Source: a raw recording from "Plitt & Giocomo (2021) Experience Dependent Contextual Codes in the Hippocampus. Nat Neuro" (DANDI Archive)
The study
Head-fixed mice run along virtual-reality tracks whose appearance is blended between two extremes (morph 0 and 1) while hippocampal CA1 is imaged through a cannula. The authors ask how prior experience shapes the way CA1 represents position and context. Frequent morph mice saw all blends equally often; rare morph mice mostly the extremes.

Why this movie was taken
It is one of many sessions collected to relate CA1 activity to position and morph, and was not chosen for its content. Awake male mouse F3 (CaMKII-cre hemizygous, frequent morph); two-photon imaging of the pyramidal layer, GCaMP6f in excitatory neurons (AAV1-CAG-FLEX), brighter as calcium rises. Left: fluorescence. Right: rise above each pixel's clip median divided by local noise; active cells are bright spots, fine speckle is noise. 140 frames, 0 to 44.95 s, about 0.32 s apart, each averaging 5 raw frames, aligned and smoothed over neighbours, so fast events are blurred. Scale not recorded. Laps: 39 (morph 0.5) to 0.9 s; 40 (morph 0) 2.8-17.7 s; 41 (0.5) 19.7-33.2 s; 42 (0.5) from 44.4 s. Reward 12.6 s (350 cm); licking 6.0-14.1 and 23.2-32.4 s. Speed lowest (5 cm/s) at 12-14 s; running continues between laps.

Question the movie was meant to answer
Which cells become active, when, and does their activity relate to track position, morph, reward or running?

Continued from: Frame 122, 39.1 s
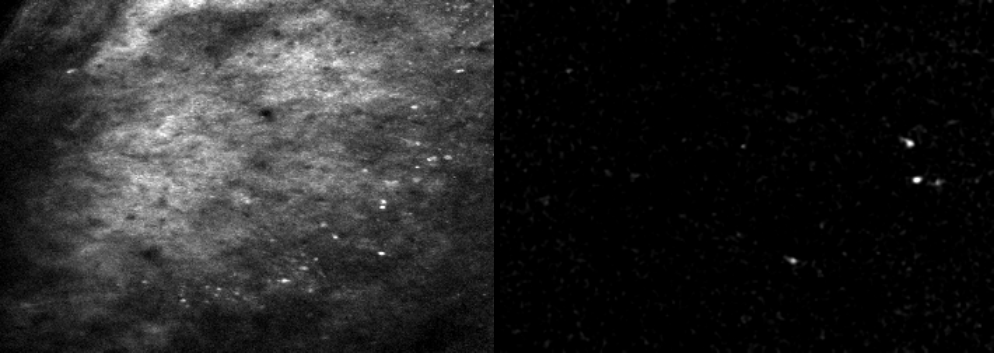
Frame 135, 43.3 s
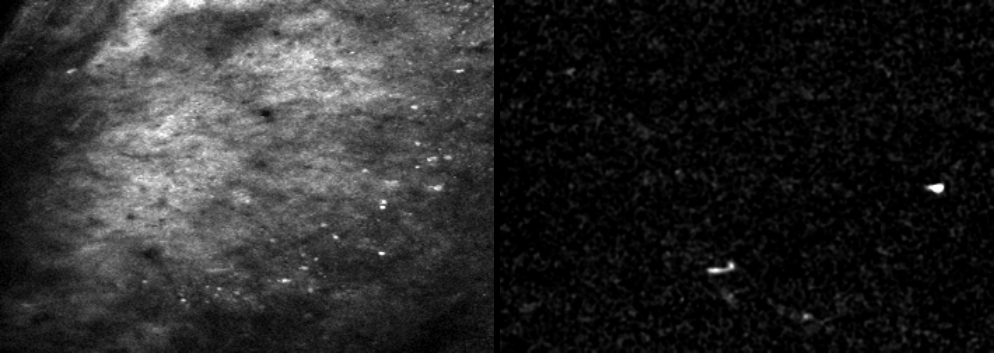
CA1 drops almost silent between laps, then one neuron begins sustained activity more than two seconds before lap 42 appears. The 39.1 s group is gone by 39.8 s except for a trace of the compact cell, so its spiking probably stopped. A compact site and a curved one beside it, faint at 39.8 s, strengthen by 40.1-40.4 s and are lost by 41.4 s, consistent with a brief burst; they could be two neurons or a soma and its dendrite.

At 42.0 s a tapered neuron is active alongside three weaker cells. Only the tapered one grows, becoming strong in the raw fluorescence at 42.7 s and staying so at 43.3 s, probably through continued firing. It is one of the neurons that fired before reward on lap 40 (11.6-12.3 s), so the same cell is active both on the track and off it, and more strongly here. By 43.3 s an elongated, hooked site, probably a soma with its dendrite, has also become strong.

No track, licking or reward coincides; running, elapsed time or distance, or anticipation of the next lap could contribute. Because the cell fires in both settings, its pre-reward burst need not have been about reward.

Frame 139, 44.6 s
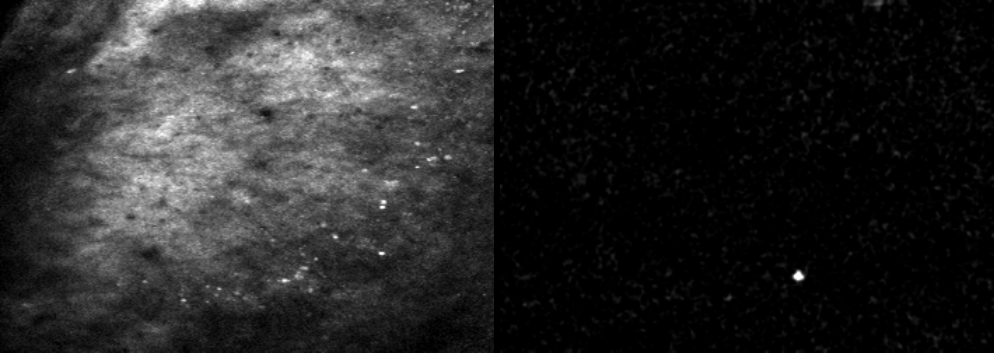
CA1 hands its activity to a single neuron around the start of lap 42 (morph 0.5), after the between-lap cells wind down. The tapered neuron shrinks from 43.7 s and is a trace by 44.3 s, having also lost its spot in the raw fluorescence, so its sustained firing probably ended before the track appeared. In the hooked site the rounded tip fades before the straight part; if the tip were the soma it should outlast its dendrite, so my soma-and-dendrite reading needs the straight part to be the soma, or two neurons. A compact neuron nearby, diffuse at 43.3 s, is strong at 43.7-44.0 s and a trace by 44.6 s, a brief burst.

The new neuron is faint at 44.3 s, with a thin process, and intense by 44.6 s. With lap onset at 44.4 s and frames blurred together, its start cannot be placed before or after the track. It is the compact cell that fired mid-track at 26.8-27.5 s on lap 41, right beside but distinct from the sustained between-lap neuron of 18-19.4 s, so it is not tied to one track position. Lap 41, at the same morph, recruited no strong cell this early, so track onset alone seems insufficient.

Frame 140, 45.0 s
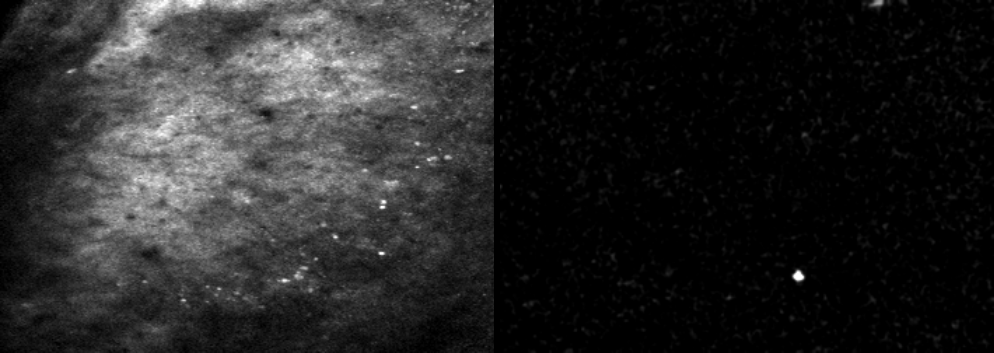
CA1 stays nearly silent just over half a second into lap 42, with one neuron still strongly active and one more starting. The strong cell keeps much the same intensity and compact shape it had at 44.6 s, so it may still be spiking. GCaMP6f decays slowly enough, though, that a burst ending in the last few hundred milliseconds could look similar, and no later frame tests this. The site cut off by the field edge brightens from nothing at 44.3 s to moderate. The tissue beside it is steady, so another neuron is probably starting to fire. It belonged to lap 41's first group, so at least one member of that group returns at the start of a lap in the same morph, a few tenths of a second earlier. It also burst near lap 40's end, so it is not only a lap-start cell.

The rest of lap 41's group appeared 0.7-1.0 s after onset, so the clip ends too early to tell whether it follows. Across the clip, activity passes between small groups both on and off the track, without requiring licking or reward. That fits place fields on the track, but so few laps cannot separate position from morph, running or elapsed time.

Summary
CA1 pyramidal neurons turn CA3 and entorhinal input into sparse output. Each fires briefly, and GCaMP6f reports the resulting calcium with a slower decay. Throughout the movie, only small, scattered groups were active, and membership usually changed within one to three seconds. On lap 40, cells appeared early (3.9-4.9 s), around lick onset (6.1-7.1 s) and mid-lap, when one neuron and its probable dendrite dominated (9.1-10.0 s). Eight sites were strong at 11.6 s, before reward; near silence at 12.9-13.9 s followed, and at 14.6-14.9 s several of them returned with new ones. Between laps, one neuron stayed active from about 18 to 19.4 s. Lap 41 recruited cells at 20.4-20.7 s, passed through further groups, and left only faint sites at 33.3 s. One neuron burst just after the track ended (33.6-34.0 s), and activity restarted without a track by 35.9 s, including one sustained neuron (42.0-43.7 s). Early in lap 42, one neuron was strong (44.6-45.0 s) and a second was starting.

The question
The movie answers this partly. Two sites repeated at matched positions on laps 40 and 41: a compact cell peaked at about 329 and 333 cm, the second time without reward, and an elongated pair was lit at about 165-210 and 95-245 cm. Both fit place fields shared by morphs 0 and 0.5. Most cells did not repeat. The early-track groups had no member in common, only one of eight strong pre-reward sites was strong there again, and of seven sites strong on both laps one matched within 30 cm, about what chance gives. In clips from two other mice, laps of the same morph re-fired 8 of 8 and 11 of 12 shared strong sites within 30 cm, so repeats can be seen this way. The turnover here therefore hints at morph-dependent remapping, but one complete lap of each type cannot exclude speed, reward or lap-to-lap change. Activity between laps (18.1-19.4 s, 35.9-43.7 s) shows that the track, licking and reward are not required. Licking does not sustain firing, since cells fell silent during it (12.9-13.9 s, 24.6 s). Running speed alone does not set activity: few cells were active at 5 cm/s (12.9-13.9 s), but equally few at 46 cm/s (34-36 s).

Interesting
First, many neurons fire in different circumstances. One was strong at lap 39's end, early in lap 41 and between laps (0.0, 20.7, 36.2 s). Two mid-lap 40 cells fired again between laps (19.1 s), as did an early lap 40 cell (37.2-39.1 s) and a pre-reward cell (42.0-43.7 s). The strong cell at 45.0 s is not the between-lap cell of 19.1 s but its close neighbour, which also fired at 26.8-27.5 s. Neurons may have several fields or be unusually excitable. I am confident the sites are the same, less so that each is one cell. Tracking segmented cells over all laps would test this.

Second, CA1 surged, then quietened around reward (11.6-13.9 s), and several of the same cells returned once running resumed, within about 30 cm. Slowing may withdraw running-related drive from place cells. The quiet itself is probably real, since the tissue stayed sharp; confidence in its cause is low. Comparing rewarded and unrewarded stops, with ripple recordings, would help.

Third, thin processes often light beside compact bodies, and a far process faded first at 10.0 s. This suggests dendritic calcium entry with faster clearance. Confidence is moderate, since weak signals reach noise sooner. Faster, higher-magnification imaging of sparsely labelled cells would separate these.

